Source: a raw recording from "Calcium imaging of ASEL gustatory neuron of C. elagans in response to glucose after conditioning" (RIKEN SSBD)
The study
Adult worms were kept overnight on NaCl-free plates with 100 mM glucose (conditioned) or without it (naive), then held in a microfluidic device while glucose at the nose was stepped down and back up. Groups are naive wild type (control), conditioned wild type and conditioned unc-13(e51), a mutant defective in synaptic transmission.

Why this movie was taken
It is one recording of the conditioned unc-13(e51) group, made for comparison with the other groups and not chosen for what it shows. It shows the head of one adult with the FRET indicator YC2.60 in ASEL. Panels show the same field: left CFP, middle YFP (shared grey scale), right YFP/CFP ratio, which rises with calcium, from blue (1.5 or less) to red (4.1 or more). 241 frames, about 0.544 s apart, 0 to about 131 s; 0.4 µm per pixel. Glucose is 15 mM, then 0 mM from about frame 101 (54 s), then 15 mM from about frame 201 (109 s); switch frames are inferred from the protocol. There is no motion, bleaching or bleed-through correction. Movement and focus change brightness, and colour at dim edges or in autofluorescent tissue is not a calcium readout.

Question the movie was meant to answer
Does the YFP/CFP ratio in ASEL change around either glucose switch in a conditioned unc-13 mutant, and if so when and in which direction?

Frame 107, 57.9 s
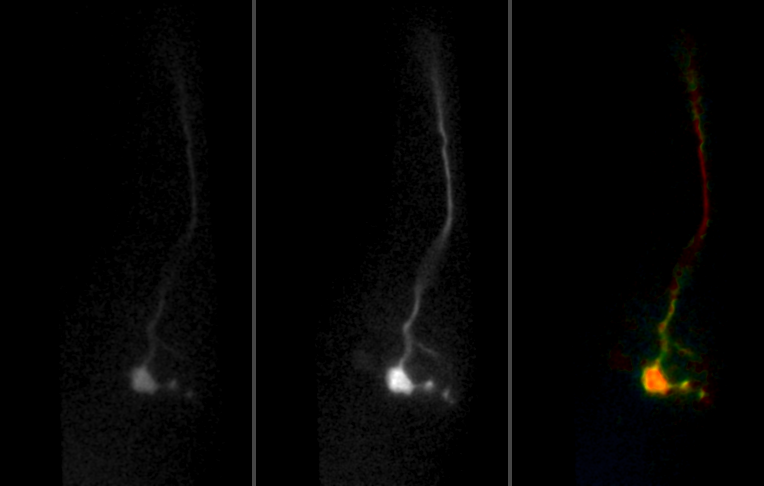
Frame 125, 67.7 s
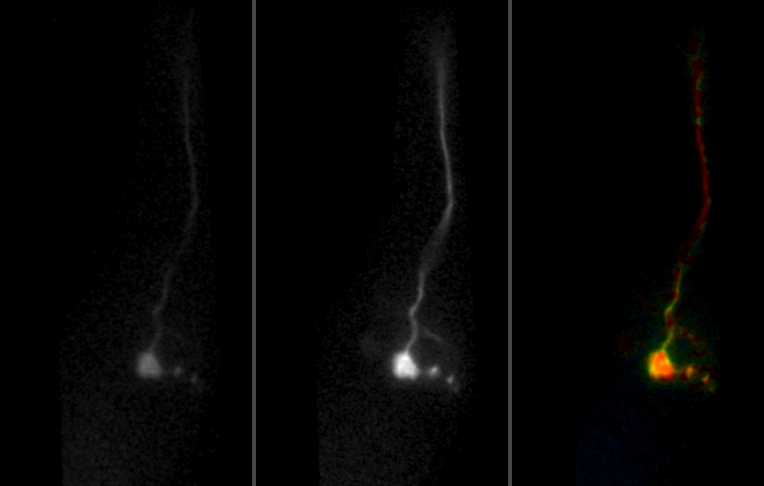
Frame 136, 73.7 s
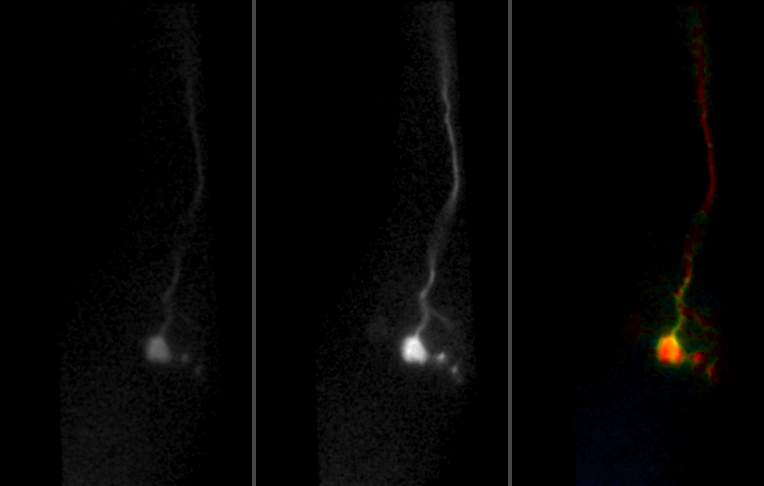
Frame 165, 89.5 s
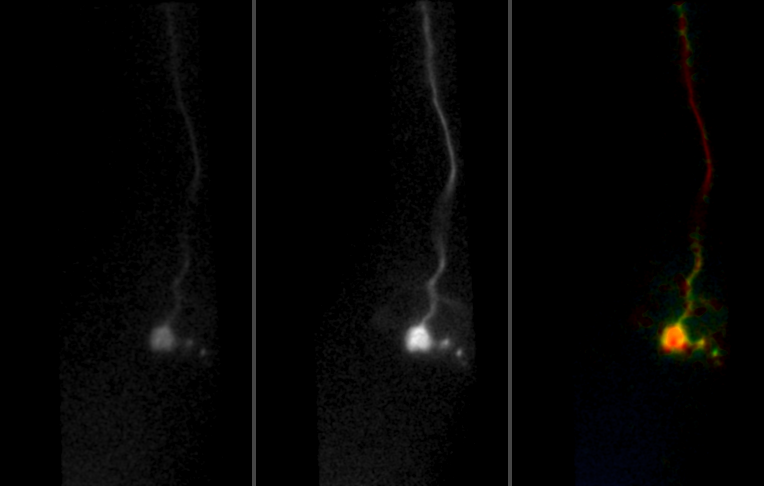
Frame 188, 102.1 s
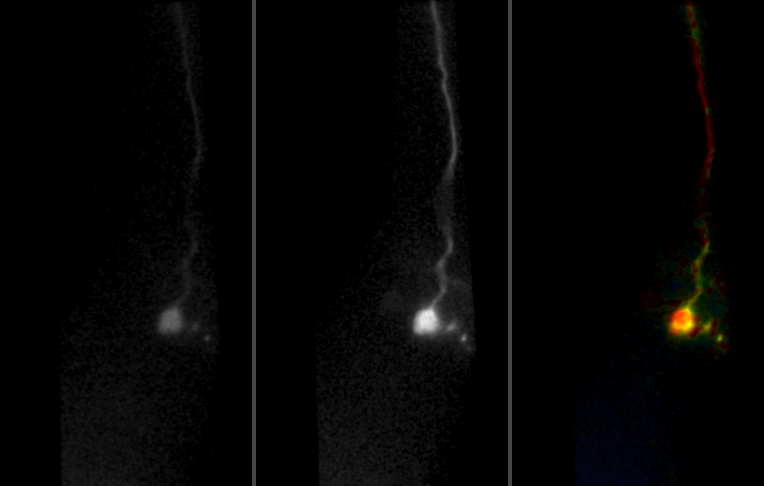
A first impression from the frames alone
Glucose removal switches ASEL into a plateau lasting about 50 s with no overall decay in a conditioned unc-13 mutant. Seen: the soma ratio goes from about 2.3 at 54.0 s to 3.8 by 57.9 s. It stays generally high and reaches its maximum as late as 97.7 s, with no net adaptation. CFP dims as YFP brightens at onset while the soma barely moves. Inference: glucose may act as a tonic brake, so its absence leaves a maintained depolarization, unlike a decaying sensory transient. Survival without UNC-13 favours ASEL's own sensing. Limits: YC2.60 is a high-affinity indicator that may compress the top of the response, and osmotic change, flow, peptides or gap junctions are not excluded. Other recordings checked were not uniform: one unc-13 animal rose late and one recording showed no clear time-locked rise.

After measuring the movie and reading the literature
Removing glucose keeps ASEL calcium high in unc-13
In this one synaptic-release mutant worm, removing glucose from the nose quickly raised calcium in the taste neuron ASEL and kept it high for about 46 seconds; only one of three other mutant worms checked did the same, and the source paper already reports a high level during low glucose as a group result.

Several tests that the mechanism needs could not be run: no mock or osmotically swapped switch, no lower-affinity indicator and no peptide or gap-junction mutants are among these movies. One test that could be run came out weak: conditioned against naive decay gives p = 0.07 by slope and 0.18 by mean change.

What is seen is solid for this worm. When glucose left the nose, ASEL calcium rose within about three frames and stayed up. The cell-body YFP/CFP ratio went from 2.42 to 3.67 by frame 104 and 3.86 by frame 108. CFP fell as YFP rose, and dendrite and putative axonal spot rose too, but not the haze at onset. Clipping, background offsets and repeated frames do not explain it. The movie is a single-plane recording; smoothing is spatial and cannot make a step in time.

The plateau needs a correction. It holds near 3.8 until about frame 188, some 46 s, then sags to 3.06 at frame 197 before the inferred glucose return, whose timing is uncertain. The slope over frames 106-200 is slightly negative.

It is not a uniform unc-13 feature: 2 of 4 unc-13 animals measured show it, one rises late and one has no clear step. Both conditioned wild types are sustained, so it is not peculiar to the mutant. Both naive wild types decay, keeping 0.58 and 0.33 of the early rise.

The best explanation is a sustained OFF response to glucose in ASEL that can occur without UNC-13-dependent release. That conditioning prolongs it rests on the paper's larger groups. 'Tonic brake' is untested; the final fall below baseline fits it, but YFP ends well below its start while CFP recovers, so dye loss may contribute. Peptides and gap junctions stay open. Osmotic or flow causes are unlikely given the glycerol-balanced buffer and silent ASER reported in the paper. Indicator compression may flatten the top a little.

The nearest known work is the source paper itself, PMC10503759: ASEL calcium remained high while glucose was low, the average was higher after conditioning, and unc-13 responded like wild type. Its Fig 2C caption indicates a plotted group average; the figure was not viewed. Transient ASEL salt responses and sustained salt depolarisation are related but different. What is left is variety between animals and brief collapses in 3 of 8 movies, chosen after the fact; an occupancy test is mostly against a two-state reading. The finding is confirmed, already reported and of low interest.

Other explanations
1. Focus, motion, bleaching or background artefact as the cause of the step. Against: opposite CFP/YFP changes, several compartments, offset tests, rapid onset and reversal. Under 0.03. It may shape the late sag and the undershoot.

2. Osmotic or flow response. Against: buffer set to 350 mOsm with glycerol, and ASER did not respond in the paper. For: no mock switch in these movies. About 0.07.

3. Indicator compression flattens a decaying response. For: YC2.60 is high affinity (established knowledge). Against: the trace still fluctuates between about 3.4 and 3.97, and naive cells reaching 3.36-3.65 show decay. Contribution 0.25; whole cause unlikely.

4. Spontaneous rise coinciding with the switch. Against here: 1.41 versus at most 0.15, and onset at frame 102 in 6 of 8 movies. Under 0.02 here; plausible for unc13_5.

5. Peptide or gap-junction input. Not excluded. About 0.15; compatible with a sustained OFF response.

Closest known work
PMC10503759 (passages opened): the source paper and nearest known result; same neuron, indicator, step, genotype and conclusion. It reports group values; what is left is only this single trace's detail and the variety between animals.

PMC6401061 (passages opened): ASEL depolarisation to NaCl is all-or-none, needs EGL-19 and continues during NaCl application; cites ASE calcium responses surviving in unc-13 and unc-31. Differs: NaCl increase, electrophysiology, no glucose.

PMC8429449 (passages opened): ASEL responses to NaCl return to baseline in 3.9 s; unc-13 tested for NaCl adaptation. Differs: salt, and ASEL is transient there.

PMC5705214 (abstract only): tonic versus phasic release in AWC and ASH; not ASEL calcium.

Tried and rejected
- Clipping or display scale as cause of the flat top: rejected.
- Motion, focus, background offset, duplicated or spliced frames as cause of the step: rejected. The movie is single-plane, not a projection or time average as described; spatial smoothing (2.5 px for the ratio) cannot create a step in time. It is one excerpted animal, so it cannot stand for the group.
- 'No overall decay' for the full 50 s: qualified; negative slope and late sag.
- Plateau specific to unc-13: rejected; 2 of 2 conditioned wild types are sustained.
- Plateau universal in unc-13: rejected; 2 of 4.
- Conditioning effect from these movies alone: not established, p = 0.07 and 0.18.
- Undershoot as proof of a brake: rejected, YFP loss may contribute.
- Bistability: occupancy test mostly against.
- Independent report outside the source paper: none found in the searches.

